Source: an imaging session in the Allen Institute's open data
# A motor cortex neuron that fires hardest after the reward is won

A thirsty mouse could earn water by activating one neuron in its motor cortex. The neuron was capable of this, but its strongest activity came at the wrong time. Of its 14 largest bursts, 11 arrived two to nine seconds after water had been delivered, when they could earn nothing and tended to postpone the next trial.

Those late bursts belonged to a larger event. Reward sent the surrounding cells through a slow cycle. Most fell nearly silent while the mouse drank. A small group, including the chosen neuron, then became active, while about a third of the cells took 12 to 20 seconds to recover. Performance never improved. The session therefore shows such a circuit when no learning is evident: it follows the animal's drinking and, probably, its body movements, and the task inherits those habits.

## The circuit and the task

Excitatory neurons in layer 2/3 of primary motor cortex combine sensory and other cortical input, excite one another, and drive the layer 5 cells that carry commands out of the cortex. A brain-computer interface lets the experimenter declare one of them, the conditioned neuron, to be the output. In published work with this task, mice on average roughly double that neuron's activity within 40 trials, while most other cells change little (Daie et al., 2026, bioRxiv preprint).

Here, 25 hand-picked cells were followed by two-photon imaging, 125 µm below the surface of primary motor cortex in an eight-month-old female mouse. Her excitatory neurons carried the calcium indicator GCaMP6s. Activity is given as ΔF/F, the rise in fluorescence relative to baseline, so that 1 means a doubling. The cells were recorded for almost four minutes at rest and, 22 minutes later, for 21 minutes of the task.

Each trial began with a water spout withdrawing and a sound cue. Whenever the conditioned neuron's fluorescence exceeded a fixed threshold, the spout stepped towards the mouth, faster for brighter signals. If it arrived within ten seconds, a lick released water. The next trial could begin only after a pause and after the neuron had been quiet for half a second. Every pause included a command for about 2.5 seconds of blue light, though whether light was delivered is unknown. The mouse succeeded on 28 of 77 completed trials. She licked a median of 0.08 seconds after the spout arrived and went on licking for about three seconds.

All measurements below come from this one session. Other work is cited, and proposed mechanisms are interpretations.

## The conditioned neuron has a second wave

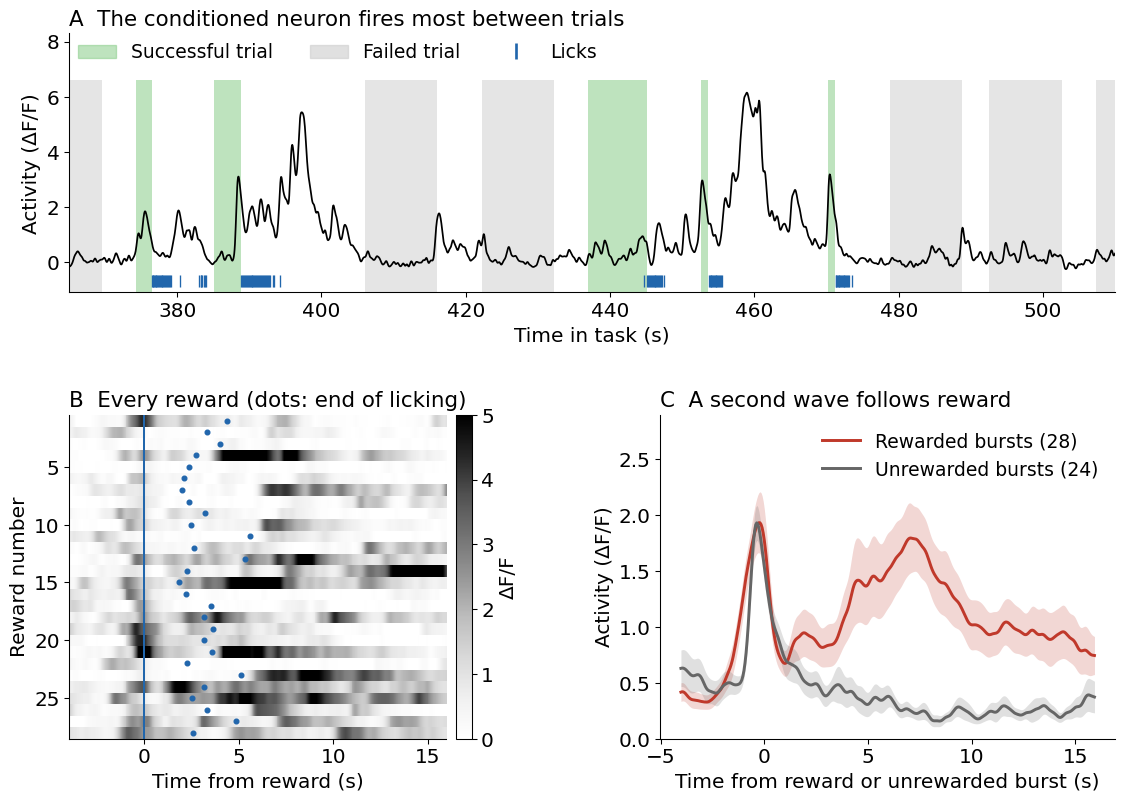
The burst that brought the spout in averaged 1.8 ΔF/F over the last second before reward. Activity dropped by about half during drinking and then rose again, peaking on average about seven seconds after reward (panels A to C; shaded bands around curves are standard errors). Between four and ten seconds after reward the neuron averaged 1.46 ΔF/F, against 0.35 at the same delay after a failed trial. That interval made up 13% of the session but held 42% of the neuron's above-threshold signal. The periods in which the neuron actually controlled the spout made up half the session and held 17%, partly because trials began when it was quiet and ended once it had fired.

A slow indicator cannot produce a fall followed by a rise, and the neuron did not simply tend to burst twice. After 24 similar bursts that brought no water, activity four to ten seconds later was only 0.28 ΔF/F. The second wave was irregular, however. It exceeded the reward-earning burst on 14 of the 28 occasions and was absent on about a quarter. At its largest it reached 6.8 ΔF/F.

Because a new trial required a quiet neuron, the wave had a cost. The 28 rewards were followed by 133 seconds of extra waiting in total, and the 49 failures by 30 seconds. Daie and colleagues also saw such delays, and attributed raised activity in the first three seconds after reward to lingering activity from the trial. In this cell the wave was a later, separate episode of firing. Its variability suggests that it accompanies something the mouse does after only some drinks, such as grooming or shifting posture.

## Drinking silences two thirds of the cells

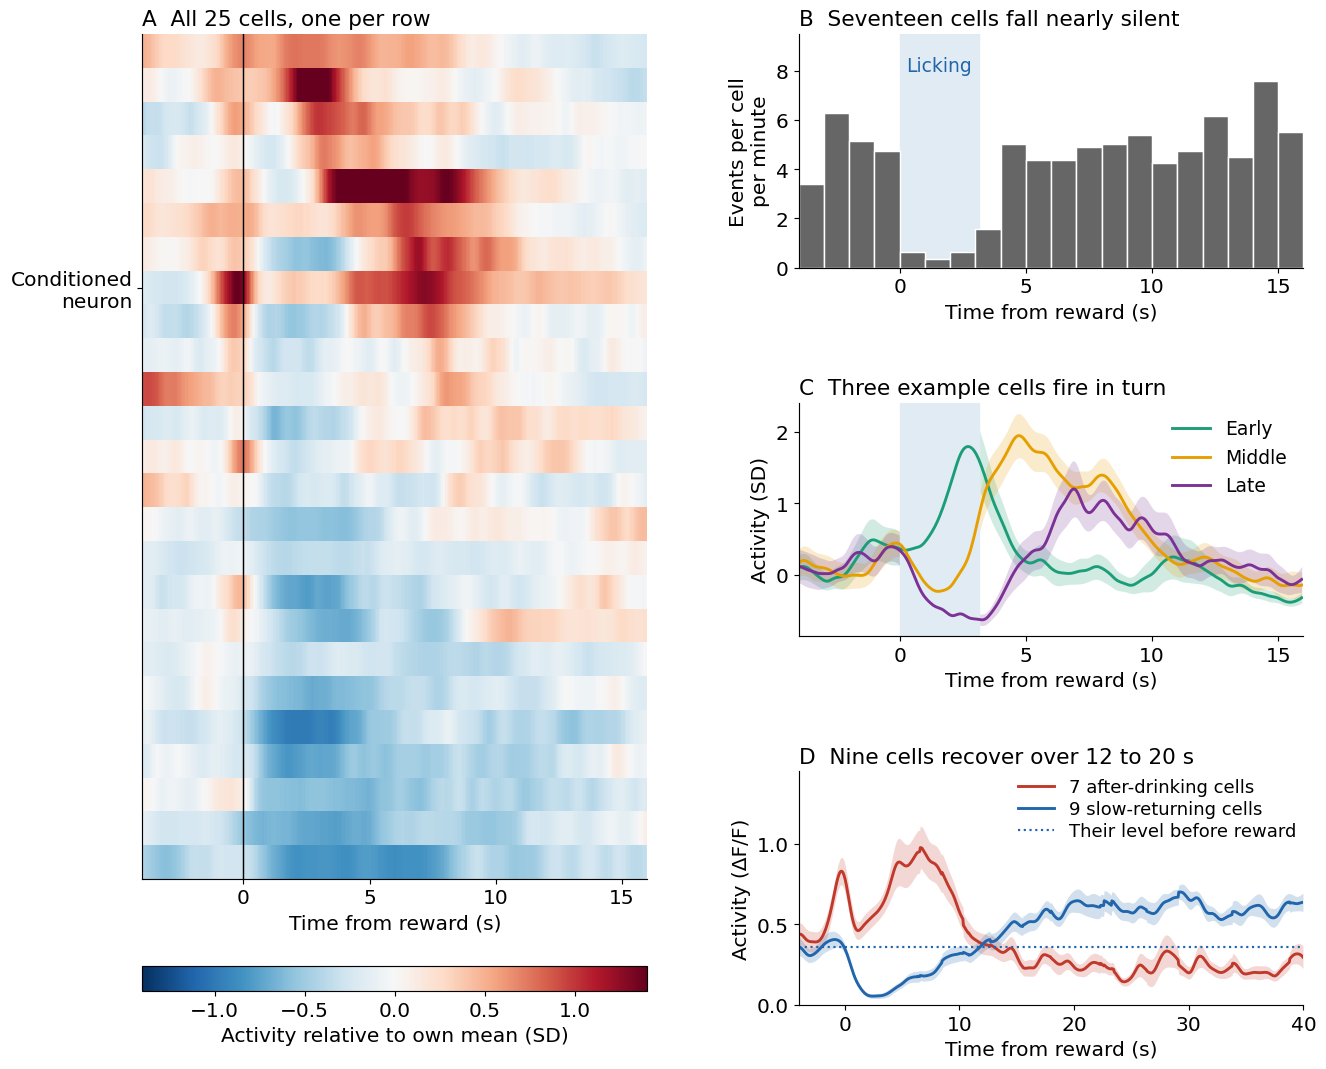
The most widespread response to reward was a loss of activity (panels A and B). One to three seconds after water arrived, 17 of the 25 cells were significantly below their usual level and three were above it. The 17 suppressed cells normally produced 7.3 calcium events per minute each, an event being a rapid rise of at least 0.5 ΔF/F. In the seconds before reward they produced about five. During licking they produced 0.6. Across 90 seconds of drinking they managed 16 events between them, where their usual rate predicts 184.

The silence began within the first second, and the group was below its average after every one of the 28 rewards. Cells picked out on half of the rewards were just as silent on the other half. The end of a failed trial caused no such drop.

Fluorescence from surrounding axons and dendrites contaminates these signals, and the background shared by all cells did dim during drinking, by about 0.06 ΔF/F. The suppressed cells fell by 0.29, however, and a slightly dimmer background cannot erase large calcium events. Eleven cells remained significantly suppressed with the shared background discounted, though few did with brain motion discounted as well. Motion is an unlikely cause, because the depth of focus barely changed during drinking and the cells were equally quiet whether or not the brain had shifted.

This balance is the reverse of that reported in anterolateral motor cortex, which helps to control the tongue. There, only 15% of responsive pyramidal neurons were suppressed during licking (Giordano et al., 2023, Journal of Neuroscience). Here the figure was 17 of 20, although the methods and cell selection differ. This experiment normally targets the forelimb region, so one possible explanation is that the limbs go still while the mouse drinks and these cells lose their drive. Active inhibition during a competing action is another. Water and licking always came together, so their effects cannot be separated.

## A slow sequence follows, and some cells take 20 seconds to settle

The cells that became active after reward peaked at different times (panels A and C). The earliest few peaked at two to three seconds, late in the lick bout. Another peaked at 4.8 seconds. Four more, including the conditioned neuron, peaked between 6.4 and 7.4 seconds. For the three examples shown, peak times on alternate rewards agreed to within about half a second. Two of the late cells had been among those suppressed during drinking, so a single cell could respond to reward with either sign, depending on when one looked.

The middle cell was strikingly regular. It responded strongly after 23 of the 28 rewards, starting at about 3.4 seconds, usually just after licking stopped. It followed the end of licking only loosely, however. Lick bouts lasted from 1.8 to 5.6 seconds, and on about a third of occasions the cell started before the last lick. Its onset scattered by 0.6 seconds relative to reward and by 1.0 second relative to the last lick, though the gap narrows when weak, late responses are counted. It may follow something with a steadier delay, such as finishing the drop of water. The blue-light command came about a second before its onset, but the same command after failures drew no response from this cell or the conditioned neuron.

Four to ten seconds after reward, the population had split. Seven cells, here called the after-drinking group, were significantly above their usual level, although two of them had already been raised before the reward. Eight of the suppressed cells had recovered as a group by about five seconds. The other nine, the slow-returning cells, were still low (panel D). They averaged 0.07 ΔF/F during drinking and 0.20 at four to ten seconds, regained their pre-reward level at about 12 seconds, and reached a plateau of about 0.6 at around 20 seconds if no new reward intervened. By then the next trial was usually under way or over.

The pattern across cells thus carried the time since the last reward. Over the first minute, that time could be estimated for held-out rewards with a correlation of 0.70 on a logarithmic scale, whereas shuffled data reached at most 0.21. Beyond 20 seconds the estimate was no better than chance. The cycle was no fixed clock, since the slow-returning cells stayed lower when the conditioned neuron's second wave was large (rank correlation −0.59 across 21 rewards). A sequence this slow is unlikely to be a chain of cells exciting one another directly. More probably the cells follow successive stages of behaviour and arousal as the mouse drinks, moves and settles.

## The after-drinking group existed before the task

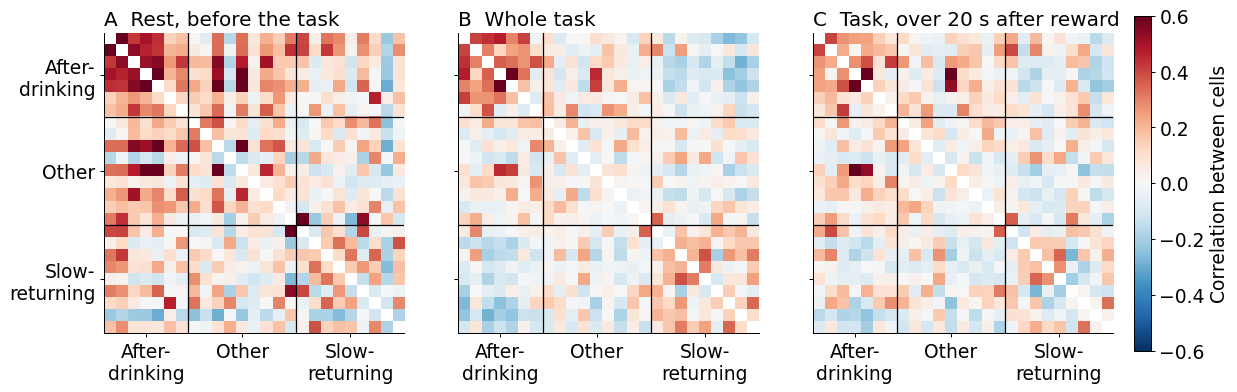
The seven after-drinking cells were already active together at rest, before the task began (panel A). Their mean pairwise correlation was 0.37, compared with 0.11 for random sets of seven cells, and fewer than one random set in 1,000 matched it. With the shared background discounted, the figures were 0.17 and 0.02. During the task the correlation was 0.26, and it was still 0.20 more than 20 seconds after any reward. The more closely a cell had followed the conditioned neuron at rest, the more active it later was after drinking (rank correlation 0.53 across 24 cells). Reward appears to recruit an existing group, though training on earlier days, which is undocumented, could have shaped it.

Over the whole task, this group and the slow-returning cells look like opponents (panel B). Their average activities correlated at −0.33, which might suggest mutual inhibition. Yet the opposition fell to −0.09, within the chance range, away from rewards (panel C). At rest the correlation was 0.29, or about zero with the shared background discounted. The after-drinking cells stayed together in every condition, while their rivalry with the other cells was mostly a product of the reward cycle.

Body movement is the best candidate for what binds them. The brain shifts slightly when a head-fixed mouse moves, and the conditioned neuron tracked shifts in depth both in the task and at rest (correlations of magnitude 0.42 and 0.56). Brain motion predicted about 30% of the neuron's variance in held-out data and about 60% of its second wave. A smaller second wave remained significant with motion discounted, as did the rise in five of the seven cells.

The shifts are unlikely to have created the signal optically. They averaged only 1.3 µm during large bursts, a small fraction of a cell's diameter, while fluorescence rose threefold or more. During 40% of the larger shifts the neuron stayed near baseline. The probable arrangement is that these cells share input related to a movement, and that the same movement displaces the brain. Movement is known to excite some motor cortex neurons and suppress others in layer 5 (Schiemann et al., 2015, Cell Reports). Which movement mattered here is unknown, because no video was available.

## Single cells are intermittent and loosely coupled

Most pairs of cells were only weakly coupled. The mean correlation during the task was 0.03, with nine pairs in ten between −0.18 and 0.32. The strongest shared pattern, essentially the contrast between the two groups, accounted for 15% of the variance, against up to about 7% by chance.

The median cell produced six events per minute, in the task and at rest alike. Rates ranged from 1 to 20, and the conditioned neuron's was 11. A typical event doubled the cell's fluorescence, and large transients fell by half in about 0.9 seconds. At a typical moment, three of the 25 cells were clearly active. Events came in clusters: 37% were followed by another within three seconds, where random timing predicts 22%. Such events probably reflect bursts of spikes riding on seconds-long rises in input. Hand-picked cells are likely to be unusually active, so the full population is probably sparser.

## A success changes how the next trial begins

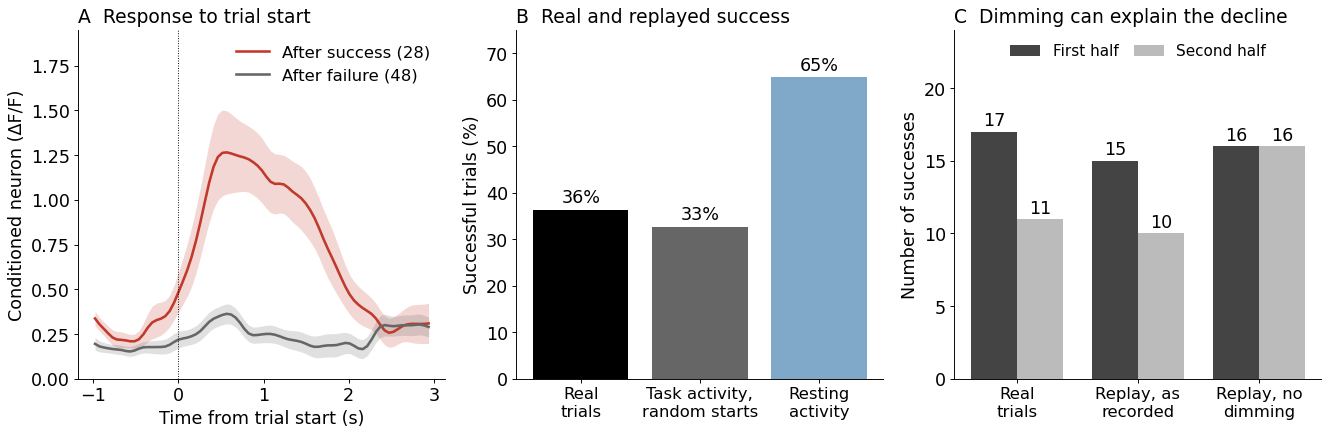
The start of a trial raised fluorescence in 15 cells within about a second, although only five rose beyond the shared background. In the conditioned neuron this response depended strongly on the previous outcome (panel A). It was 0.88 ΔF/F after a success and 0.14 after a failure. Its closest partner at rest showed the same kind of difference within the first second, and several more cells did by two seconds.

The response could win a trial almost at once. Successes within two seconds occurred on 8 of 28 trials that followed a reward, and on 1 of 48 that followed a failure. The overall chance of success differed less, at 43% against 31%, which is within chance.

Since trials started only when the neuron was quiet, an interrupted second wave might simply have resumed. That could explain part of the response: other quiet moments 4 to 15 seconds after reward were followed by a rise of about 0.3 ΔF/F. But the full response (0.84) appeared even on the eight occasions when the neuron had caused no delay. It need not be a memory of success either. After a reward the spout withdraws from right at the mouth, and the brain then shifted sideways by 2.3 µm, against 0.3 µm after a failure. The likeliest reading is that the mouse moves when the spout is taken away, and that this movement engages the neuron. Lingering arousal could add to the effect.

## The neuron did not come under task control

Success declined, from 17 trials in the first half to 11 in the second. The conditioned neuron's activity while it controlled the spout showed no trend across trials (rank correlation −0.08).

The neuron's recorded activity can be replayed through an approximation of the rule linking fluorescence to spout movement. This reproduces the outcome of 74 of the 77 trials. Replays started at arbitrary quiet moments succeeded 33% of the time, almost as often as the real trials at 36% (panel B). The neuron was therefore little more useful after the cue than at other times. Its activity at rest, matched for brightness, would have succeeded about 65% of the time, though that estimate rests on under four minutes. Its mean activity was also higher at rest than in the task, at 0.97 against 0.58 ΔF/F.

Much of the decline may be optical. The neuron's baseline fluorescence dimmed by 15% during the task, along with the rest of the field, while the threshold stayed fixed. The same activity therefore moved the spout less and less. With the dimming removed, the replay gives about 16 successes in each half (panel C). The mouse was still licking promptly at the end, which argues against loss of thirst.

Two weak trends point the other way. Across successive rewards, the reward-earning burst grew (rank correlation 0.38), as did activity in the five seconds after licking (0.42). The first is expected when a dimming cell must fire harder to succeed. The second could be an early trace of reinforcement, but it weakened when measured at a fixed delay from reward, and it is one of many trends examined.

## What this suggests

Reward can only strengthen activity that occurs, and this neuron offered a usable burst on only about a third of trials. The mouse had also just sat through 30 unrewarded trial starts, most with a motionless spout, which may have discouraged her from trying. One session cannot establish why learning failed.

It does show that a conditioned neuron can arrive with a job of its own. This one belonged to an existing, probably movement-related group that became active after drinking and when the spout withdrew. A guess worth testing is that neurons which naturally fire after consumption are harder to condition, because their strongest activity follows the reward and so cannot be credited with causing it. The slow recovery has a broader consequence. With trials about 15 seconds apart, this patch of cortex began most trials after a success while still responding to the previous drink.

